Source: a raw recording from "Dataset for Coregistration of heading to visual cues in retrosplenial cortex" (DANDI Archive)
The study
Awake mice are head-fixed under a two-photon microscope in an air-floated circular chamber with visual cues on its wall. A motor turns the chamber and the mouse walks with the floor, so its heading relative to the cues changes while its head stays still. The authors ask how retrosplenial cortex aligns the sense of heading with visual landmarks.

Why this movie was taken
It is one of many recordings of local neurons or incoming axons. Here, axons and boutons from the anterodorsal thalamic nucleus are imaged in retrosplenial cortex of male mouse SKKS094 (Slc17a7-Cre), virally labelled with GCaMP (6s in the file, 7b in the paper; brighter when an axon is active). Identical cues are on opposite walls; lighting is not recorded. One grey fluorescence panel, 1.09 µm per pixel, about 414 µm wide. The clip is an excerpt of 53.7 s, 180 frames, 0.3 s apart, each averaging 3 raw frames, binned 2x2 and lightly smoothed, with fixed contrast; motion and bleaching are uncorrected. The chamber is still from 0 to 3.8 s, then turns at about 20 degrees/s to the end; full turns are completed at 22.5 and 40.7 s. It was not chosen for its content and may be uneventful.

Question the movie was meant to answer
Does the fluorescence of these axons and boutons vary with chamber movement or heading, and if so, where and when?

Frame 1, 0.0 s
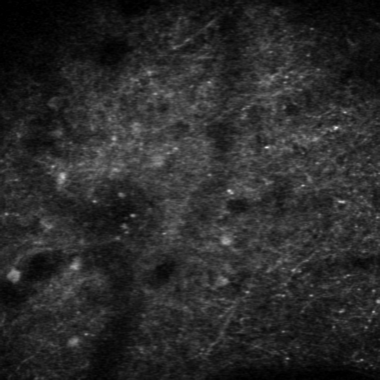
Axons from the anterodorsal thalamic nucleus run through retrosplenial cortex here, carrying the brain's heading signal to the place where it can meet visual landmarks. In other work, many anterodorsal neurons are head-direction cells, each firing most around one preferred heading. Spikes invading a bouton open calcium channels, driving transmitter release and brightening GCaMP, so each bouton reports its parent axon's firing, smoothed by slow sensor decay. Rotating the chamber should therefore activate differently tuned axons in turn, and the repeated turns will test whether the same boutons return at the same heading. Opposite identical cues leave the visual scene ambiguous by 180 degrees.

For now the chamber is still, so heading is constant. A few boutons stand out as compact points, some strung along thin axons, against a dim mesh of unresolved neurites. They may belong to axons tuned near this heading, but one frame cannot separate activity from high sensor content. Small dark gaps are probably unlabelled cell bodies, and the broader dark bands blood vessels or their shadows. Several rounded bodies about 10 to 15 µm wide are too large for ordinary boutons; they may be labelled or autofluorescent cells, including one beside a vessel-like gap.

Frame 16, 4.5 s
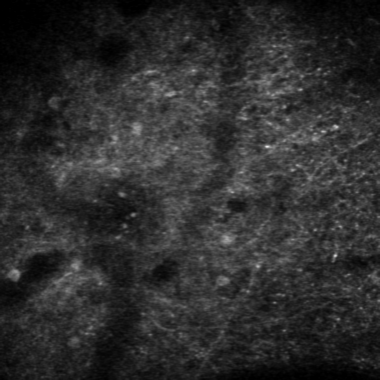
Many thalamic axons become brighter around the start of rotation, after a quieter still period. While the chamber is stationary, the mesh and several boutons slowly dim, yet a beaded axon on one flank lights along its length near 1.5 s and fades by 3.6 s, so firing probably fluctuates even at fixed heading. Dimming could reflect falling activity; bleaching alone would not allow the rebound.

By 4.5 s, with the chamber turned only about 14 degrees, the mesh has brightened widely, most densely among the axons on that same flank, and new fine segments and boutons stand out while some earlier ones are gone. A small heading change should swap a limited set of head-direction axons, so this breadth suggests an added drive from turning, walking or arousal. A small focus shift is a serious alternative: some rounded bodies have faded and others emerged. Only a repeat at the same heading can establish tuning.

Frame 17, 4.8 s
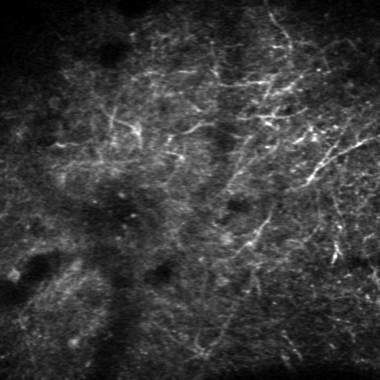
A network of long, branched processes lights up across retrosplenial cortex within one 0.3 s step, about 1 s into turning and 20 degrees from the start. The strongest forks on the axon-rich flank, where one arm was already faintly visible at 4.5 s, but separate branches also appear on the far side. Synchronous spiking could do this, since GCaMP rises in a few tenths of a second, and a burst tied to turning or arousal fits such breadth better than heading tuning.

The shapes argue for caution. Many segments are smooth, thick and forked rather than beaded, so some may be axon trunks or even dendrites of labelled cortical cells. Vessel gaps and several boutons hold their places to within about 1 µm, so there is little sideways shift. Nearly all the rounded bodies brighten or hold steady as the network lights, as a shared calcium rise would allow, while one dims, so the mouse's movement may also have brought a slightly different depth into focus. Slow decay in place would favour calcium; sudden loss would favour focus.

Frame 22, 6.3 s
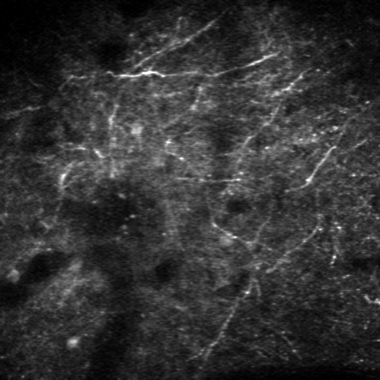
Different thalamic processes are probably becoming active in turn as heading sweeps from about 20 to nearly 50 degrees. A diagonal process and the steeper arm of the fork on the axon-rich flank peak around 5.1 to 5.4 s, then fade in place over roughly a second, as expected from calcium clearance and slow GCaMP decay. At 6.0 s a process more than 200 µm long lights along its whole visible length within one 0.3 s step, as does a diagonal one beside it, while the earlier ones keep dimming. An action potential sweeps an axon that fast, so the whole length would brighten together.

This staggered order weakens the idea of one shared turning burst and suits heading tuning better, though a depth change could still swap processes. The fork's arms peak at different times, suggesting two crossing axons rather than one branched axon. A rounded body with short radiating processes brightens and fades; it may be a labelled cortical cell.

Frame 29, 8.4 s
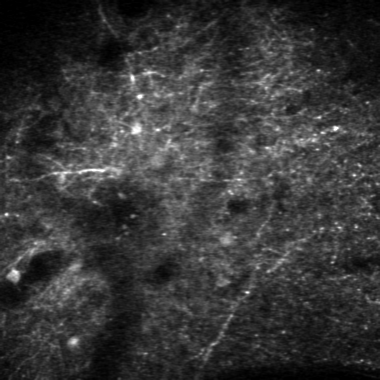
A new set of processes takes over as heading sweeps from about 50 to 90 degrees. The long process that lit at 6.0 s and its diagonal neighbour dim in place through 7.2 s, the long one shrinking to its thickest stretch. This gradual loss favours calcium clearance and slow GCaMP decay over sudden focus loss. By 7.8 s a thick, smooth process beside the large dark area has lit, and it dims only slightly by 8.4 s. Boutons on the axon-rich flank also brighten, while a long beaded axon stays visible throughout, so not everything follows the turnover.

The rounded body with radiating processes brightens together with one of them, strengthening the case for a labelled cortical neuron. A small compact spot nearby and the body beside the vessel gap brighten too. Some smooth processes are therefore probably dendrites, not thalamic axons. Such grouped onsets may reflect heading-selective input or a shared movement or arousal drive, and a small depth shift could contribute; the next turn can test this.

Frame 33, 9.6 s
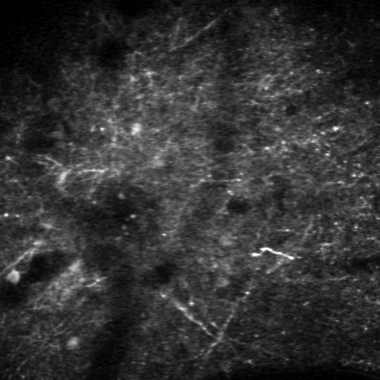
Another group of processes becomes active as heading passes about 100 degrees, while the previous group quiets. A kinked process about 50 µm long, only faint at 8.7 s, becomes the brightest structure by 9.0 s and stays bright through 9.6 s. A diagonal process near the long beaded axon appears in the same 0.3 s step. The two may belong to one neuron, to separate axons with similar tuning, or to processes sharing a movement-related drive. Nearby boutons and cell-body gaps hold their places, and the brightness persists, so a calcium rise fits better than a brief movement artefact, although a lasting depth shift remains possible. The kinked process probably ends where it leaves the focal plane.

The thick smooth process beside the dark area dims, yet its forked neighbour strengthens, so adjoining branches do not follow one time course. The compact spots near the rounded body, which lit together with the thick process at 7.8 s, fade along with it, losing about a third to a half of their brightness by 9.6 s, so they may be parts of the same arbor. The beaded axon that had outlasted earlier turnover now weakens a little too, mainly along its far segment.

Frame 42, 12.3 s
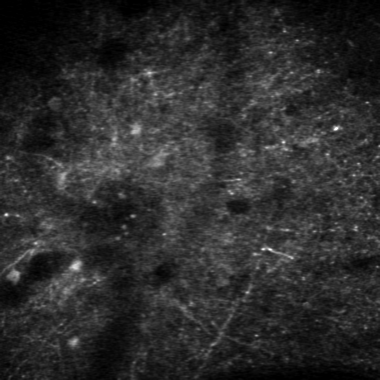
The group that switched on near 100 degrees now falls quiet as heading sweeps from about 115 to 165 degrees. The kinked process stays bright until 10.8 s, then dims in place through 12.3 s, while its diagonal partner fades over the same period. Having also started together, they probably share a drive or belong to one neuron. About two seconds of brightness followed by slow decay fits sustained firing across a band of headings, blurred by GCaMP, better than a brief movement artefact.

Another process nearby appears faintly at 10.5 s, peaks around 10.8 s and is nearly gone by 12.0 s, perhaps reflecting a shorter burst. The long beaded axon dims only gradually and remains visible along most of its length at 12.3 s, so its firing is probably falling slowly rather than stopping.

A rounded body at the rim of the vessel-like gap becomes more distinct from 10.2 s onward, while the forked process loses one arm. A slow depth drift could contribute to both. As heading nears 180 degrees, the opposite identical cue can test whether the starting pattern returns.

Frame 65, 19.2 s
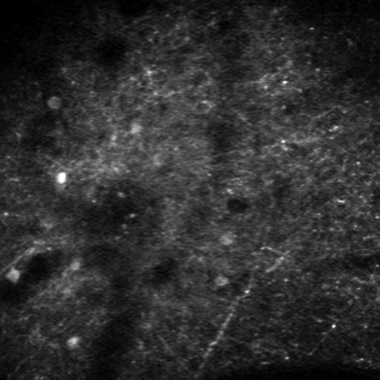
As heading passes about 180 degrees and sweeps toward 300, different processes become active in turn, but the starting pattern does not clearly return. Near 210 degrees (14.7 s), a long forked process on the axon-rich flank and several curved processes across the field light together, then are nearly gone by 15.6 s. This fork follows another course from the one near 20 degrees, so it is a different arbor and does not show that opposite identical cues recruit the same cells.

The kinked process and its diagonal partner fire again at 17.1 s (near 250 degrees), more weakly than near 100 degrees and within the same 0.3 s step. Two onsets about 150 degrees apart already weaken a single preferred heading for them, while their renewed partnership supports one neuron or a shared input.

The long beaded axon nearly disappears by 15.6 s, then brightens from about 18.6 s (280 degrees) and is strong again by 19.2 s, while a bouton on that side appears at 13.8 s and persists, consistent with activity over broad, differing heading ranges.

One rounded body brightens to a plateau from about 16.5 s as its attached process fades. It may be a cortical cell with raised calcium, but other bodies sharpen too while one at the vessel rim dims, so slow depth drift probably contributes.

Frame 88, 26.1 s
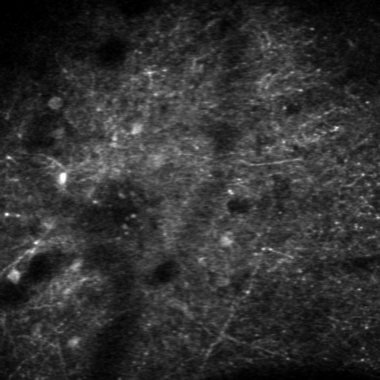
Two groups of processes from the first turn fire again, one at a different heading and one at the same. The kinked process and its diagonal partner are quiet at 21.6 s, light at 22.5 s as the first turn completes, are bright at 22.8 and 23.7 s, and are nearly gone by 26.1 s. They lit near 100 and 250 degrees on the first turn and now near 0. These three headings weaken my earlier reading of firing across a band of headings, while their repeated partnership supports one neuron or a shared input, perhaps movement-related. A drifting internal heading signal remains possible.

At 24.0 s (near 30 degrees) the long process that lit at 6.0 s (near 37 degrees) returns with its diagonal neighbour, then fades by about 25.2 s. This is the first clear return of a pattern at its earlier heading. It is what heading tuning predicts, but one match among several bursts could be chance. The broad forked network seen early in rotation does not come back.

Another forked process lights near 20.1 s (near 310 degrees) and fades over about a second. The long beaded axon stays bright through the completed turn and then dims slowly. A rounded body beside a dark gap shows a brighter rim, as a GCaMP-labelled cell with a dimmer nucleus would.

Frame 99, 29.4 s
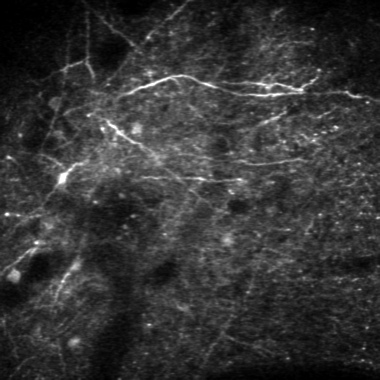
A broad network of long processes switches on together near 135 degrees of the second turn, after a quieter stretch with a few weaker, separate events. The fork on the axon-rich flank that fired near 210 degrees lights again, more faintly, at 26.7 s (near 80 degrees), so it too lacks one fixed heading. By 29.1 s a short arm and a fine process crossing much of the field have lit. In the next step, at 29.4 s, a smooth, forked process nearly 300 µm long lights up, along with branches across much of the field. The rounded cell gains bright processes on opposite sides, as a labelled cortical neuron with dendrites would. Much of this network may therefore be dendritic, perhaps driven together by shared input or arousal.

On the first turn this heading found the kinked pair active but no such network, so heading alone explains it poorly. It resembles the 4.8 s event, yet rotation is now steady, so turning onset is not required for such bursts. The long beaded axon continues its slow dimming. Boutons hold their sideways positions, and compact spots and most rounded bodies keep nearly the same brightness as the network appears, so a calcium rise fits better than a sudden depth shift.

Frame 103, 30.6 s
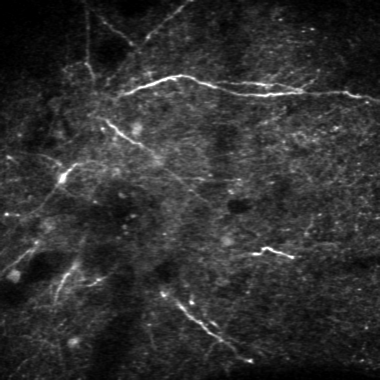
The kinked process switches on for a fourth time, near 155 degrees, together with a diagonal process that is probably its earlier partner. Neither is distinct at 30.0 s; both appear at 30.3 s and are much brighter by 30.6 s, the steep rise expected when GCaMP follows a burst of spikes. On the first turn they were fading at this heading, so four onsets at four headings (near 100, 250, 0 and 150 degrees) argue further against fixed tuning and for one neuron or a shared, possibly movement-related input. The diagonal is thick, with short bright bodies alongside, and could be a dendrite.

The broad network fades unevenly. The long forked process and the rounded cell stay bright, while several finer branches dim and a curved one is gone by 30.0 s. A brief depth shift alone explains this mixture poorly, so calcium in those lasting processes is probably genuinely raised. The pair joins about a second after the network, suggesting a separate drive.

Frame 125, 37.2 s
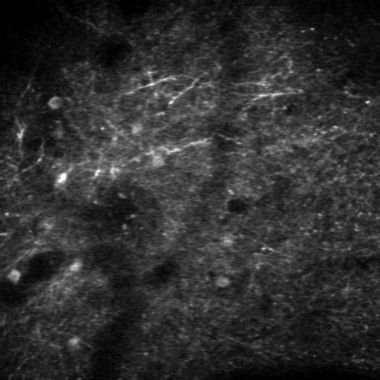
The same ensemble of long processes fires a second time, about 115 degrees after its last onset. The long forked process, the diagonal one, the branches beyond them and the rounded cell's processes fade by 31.8 to 32.7 s and are largely gone by 33.9 s. All are bright again at 35.1 s (near 250 degrees), and most are dim or gone by 37.2 s. Such faithful partnership suggests one branching neuron or a few cells sharing an input, probably including the rounded cell, rather than an axon set with one fixed heading preference.

Two other groups fire in between. At 31.8 s (near 180 degrees) the fork on the axon-rich flank lights again. It fired near 205 degrees on the first turn, but also near 80 degrees at 26.7 s, so the near match is weak evidence for tuning. The kinked process and its diagonal partner, fading by 32.4 s, rise afresh at 33.0 s (near 205 degrees) while the network is almost silent, then dim as it returns. That independence weakens a depth-shift explanation, though a rounded cell that emerges by 33.9 s could still reflect slow drift.

By 37.2 s (near 290 degrees) a different long process and a branched one near the tissue edge have lit, while many small boutons change little.

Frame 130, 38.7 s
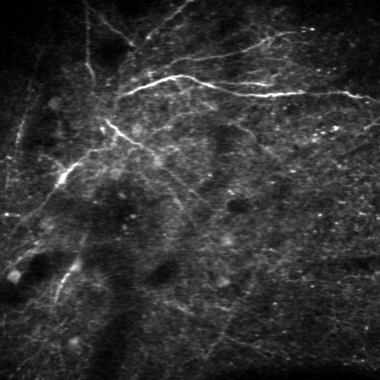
The forked ensemble fires again after only about 65 degrees of further turning, its third onset this turn, so neither fixed heading tuning nor the 180-degree symmetry of the cues explains it well. By 38.1 s (near 310 degrees) the ensemble is almost silent; at 38.4 s the long forked process, the diagonal one and the rounded cell's processes light together, and they brighten further by 38.7 s, as GCaMP would after a burst of spikes. The separate long process seen at 37.2 s fades in place before this, so it probably follows another drive.

The long beaded axon, nearly invisible for several seconds, brightens again by 37.8 s (about 295 to 300 degrees), before the main burst, with a finer branch crossing it. One turn earlier it also came back from silence near 280 to 290 degrees. The second rise is only about half as strong, but two onsets one turn apart at nearly the same heading are the best hint so far of a heading-tuned thalamic axon.

The rounded cell stays bright while its processes are dim, then extends bright processes from opposite sides, supporting a cortical neuron whose thick soma clears calcium more slowly than its dendrites. A process joined to a body near the vessel gap lights with the ensemble. A bouton cluster on the axon-rich flank brightens too, perhaps reflecting shared arousal. Some rounded bodies dim, so slight depth movement may contribute.

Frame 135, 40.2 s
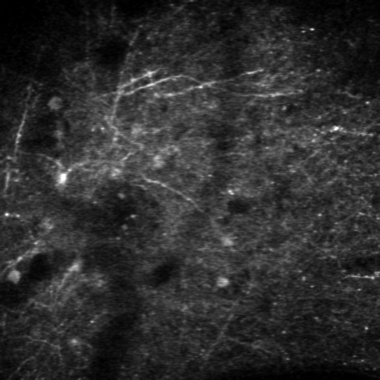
A second group of processes fires about a second after the forked ensemble, as heading sweeps from about 320 to 350 degrees. Between 39.0 and 39.3 s (near 330 degrees) a steep process, short branches crossing the forked process and a diagonal one beyond them all light together, then dim gradually in place through 40.2 s. Meanwhile the forked ensemble is already fading. Both groups are visible at once and boutons hold their places, so two calcium transients fit better than a depth swap. The groups overlap in space but not in timing, so they are probably interwoven arbors of different neurons.

Several of the ensemble's finer branches nearly vanish by 39.3 s while its main trunk lingers. Thin processes generally clear calcium faster, though they may simply have started dimmer. The rounded cell likewise keeps a bright soma as its processes fade.

On the bouton-rich side, a short beaded axon and a separate segment near the tissue edge brighten from about 39.0 to 39.6 s and persist. Both were dim when this heading passed one turn earlier, near 21 s, so heading alone does not explain them.

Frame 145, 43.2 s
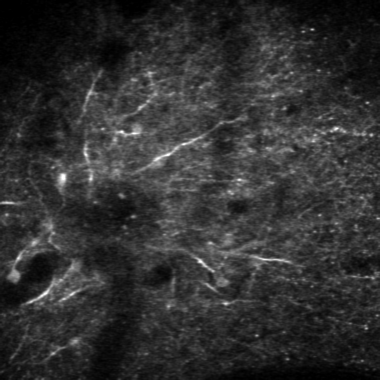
A different, wider set of processes fires near 50 degrees of the third turn, after the forked ensemble and the second group have both faded almost completely by 41.1 s. First, near 20 degrees (41.7 s), part of the forked ensemble returns with one process of the rounded cell. The steep process and the diagonal beyond it do not join, and the burst has mostly faded by 42.3 s. So ensemble branches can be recruited separately, which argues against a single branching neuron. The long process that lit near 30 to 37 degrees on both earlier turns stays quiet as that heading passes, which weakens it as a heading-tuned candidate.

Between 42.6 and 43.2 s a straight process about 130 µm long, a steep one and several around the vessel-like gaps light together. A curved one joins a body at a gap's rim, suggesting another labelled cortical cell with a dendrite. Shared input or arousal could recruit such scattered arbors. Boutons hold their places, but one rounded body vanishes by 42.3 s, so a depth shift may contribute.

The beaded axon on the bouton-rich flank, which had been dimming, brightens again with this burst, while the segment near the tissue edge stays visible but slowly dims. Presumed thalamic axons therefore do not all follow one drive, and some may share the burst's timing.

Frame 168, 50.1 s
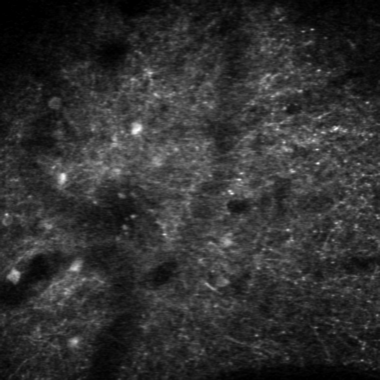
A group of long processes fires twice, about 60 degrees of turning apart, so a single preferred heading explains it poorly. The earlier burst fades unevenly: the straight process is nearly gone by 44.4 s, while the steep one and those around the vessel gap last longer. Near 90 degrees (45.3 s), a long curved process, a fork on the bouton-rich side and branched processes near the tissue edge light together. Most dim by 46.8 s, then return near 150 to 160 degrees (48.3 to 48.9 s) and are largely gone by 50.1 s. Shared input to interwoven arbors, perhaps movement-related, fits best.

A beaded process beside the fork starts with the first burst but outlasts it, still bright at 47.7 s, and is a better candidate thalamic axon. The segment near the tissue edge also peaks with the first burst and then fades slowly. The long beaded axon stays almost dark through headings where it was bright on both earlier turns, so its activity, or its place in the focal plane, has changed.

Several rounded bodies become more distinct from about 46.8 s and stay so, which suggests slow depth drift or lingering somatic calcium.

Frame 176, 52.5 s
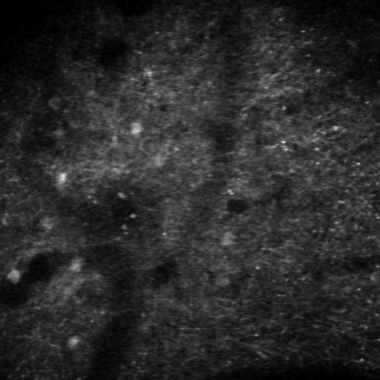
Another brief burst recruits scattered processes near 205 to 215 degrees, then the tissue quiets. A forked process near the tissue edge lights by 51.0 s. Its upper arm fades by 51.6 s while another branch becomes clearer, joined by fine processes across the field, and nearly all are gone by 52.2 s. The staggered onset suggests interwoven arbors sharing a brief input. A burst at 14.7 s came at a similar heading, but its main fork lay on the axon-rich flank, and the ensemble was silent around this heading on the second turn, so heading tuning remains unsupported.

A small bouton cluster on the axon-rich flank brightens by 51.3 s and stays distinct at 52.5 s while many neighbours dim, so these boutons probably belong to a separately driven thalamic axon. The mesh and the brightest rounded body also dim between 51.6 and 52.5 s, too fast for bleaching alone. Falling shared activity could explain this, but so could a small depth shift, since structures keep their sideways positions.

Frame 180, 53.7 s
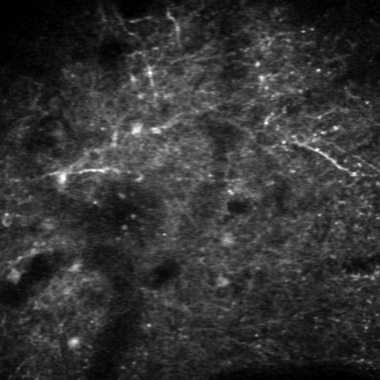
A group of processes from the first turn fires again as the clip ends, near 250 degrees, after a quiet stretch to 53.1 s. At 53.4 s the thick smooth process beside the large dark area lights in one 0.3 s step, passing close to the rounded cell, together with compact spots and finer branches that lit with it at 7.8 to 8.4 s. A long process crossing the field joins them. By 53.7 s, a bright process about 80 µm long on the axon-rich flank and a kinked one near the tissue edge have joined or strengthened. The forked ensemble's trunk stays dark, although this is near the heading where it fired at 35.1 s.

The group's two onsets are about 170 degrees apart, as opposite identical cues might predict. However, it stayed silent at both headings in between, and other groups repeat at many spacings, so this is probably chance or a shared input. Depth movement may contribute: boutons soften at 52.8 to 53.1 s and then recover, and the long process's far limb dims within 0.3 s.

Overall, fluorescence varies strongly during rotation, but most large events look like cortical arbors sharing input. The long beaded axon's two returns near 280 to 300 degrees are the best hint of thalamic heading tuning, which remains unproven; bouton traces over more turns, with depth drift controlled, could test it.

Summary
Anterodorsal thalamic axons bring a heading signal to retrosplenial cortex, and GCaMP in their boutons reports their firing, slowed by calcium clearance and sensor decay. Here those axons share the view with large smooth processes, many probably dendrites of labelled cortical neurons.

At rest the boutons, mesh and rounded bodies dim slowly. About 1 s into turning, a broad network lights (4.8 s) and the whole field brightens by about half; from 6 to 12 s smaller groups brighten in turn. Large processes usually lose half their brightness in about 1 to 3 s, as calcium signals would. Several groups then repeat. A kinked process and its diagonal partner fire at 9.0, 17.1, 22.5, 30.3 and 33.0 s. A fork on the axon-rich flank lights at 14.7, 26.7 and 31.8 s. A forked ensemble lights at 29.4, 35.1 and 38.4 s, partly again at 41.7 s. Further bursts come at 43.2, 45.3, 48.3 and 51 s, and the group of 8.1 s returns at 53.4 s. Slow depth drift probably contributes to the rounded bodies' changes, but the repeats in place argue for calcium.

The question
Partly. Fluorescence varies strongly during rotation, in boutons on the axon-rich flank and in long processes across the field. The broad rise at 4.5-4.8 s, just after the 3.8 s start, is consistent with a movement or arousal effect. Two recordings from another mouse also brighten, by about 30-35% within 1.5 s of the start, but another field in this mouse shows little change. Each clip has only one start and no later still period.

Heading tuning is not shown. The forked ensemble lit near 135, 250 and 310 degrees in one turn, and the kinked pair near 100, 250, 0, 150 and 205. One process returned at nearly the same heading (6.0 and 24.0 s, near 30-37 degrees) but not on the third turn; among six repeating groups of long processes, one such match could be chance. The best thalamic hint is the long beaded axon: after near silence it brightened near 280-290 degrees on the first turn (18.6 s) and near 295-300 on the second (37.5 s). It also rose at the start of turning, stayed on for different spans, was weaker the second time, and was almost dark during the third turn. Among 542 bright points, 26 repeated their heading profile between the first two turns, against about 5 expected from misaligned turns, but about ten of these lie along that one axon and the third turn does not confirm the set. Under three turns and uncorrected depth motion leave this open.

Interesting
1. Some signal probably comes from cortical neurons. At 29.4 s a rounded cell has bright processes on opposite sides, and at 40.2 s its soma stays brighter than they do. Similar long processes appear in other axon recordings of this dataset. In other work, anterior thalamic axons meet the apical dendrites of small pyramidal cells in the uppermost layer (PMC8233040), so both could lie in one image plane. I am fairly confident it is a neuron; how it was labelled is unknown. Retrograde uptake of virus or direct cortical labelling are guesses. Volumetric imaging and post-hoc histology could test this.

2. Scattered processes fire together, sometimes only in part (41.7 s), while the kinked pair follows its own timing. This may reflect cortical neurons sharing input during walking or arousal. I am moderately confident in the co-activity, less in its cause. Tracing the arbors and recording gait and pupil, with and without rotation, would help.

3. The long beaded axon came back one turn apart within about 15-20 degrees of heading, yet ended differently each time. It could be a head-direction axon whose gain or anchoring drifts, an axon driven by movement, or one leaving the focal plane. My confidence is low. Many turns in both directions, in light and darkness, with depth-corrected imaging of this axon could separate these.

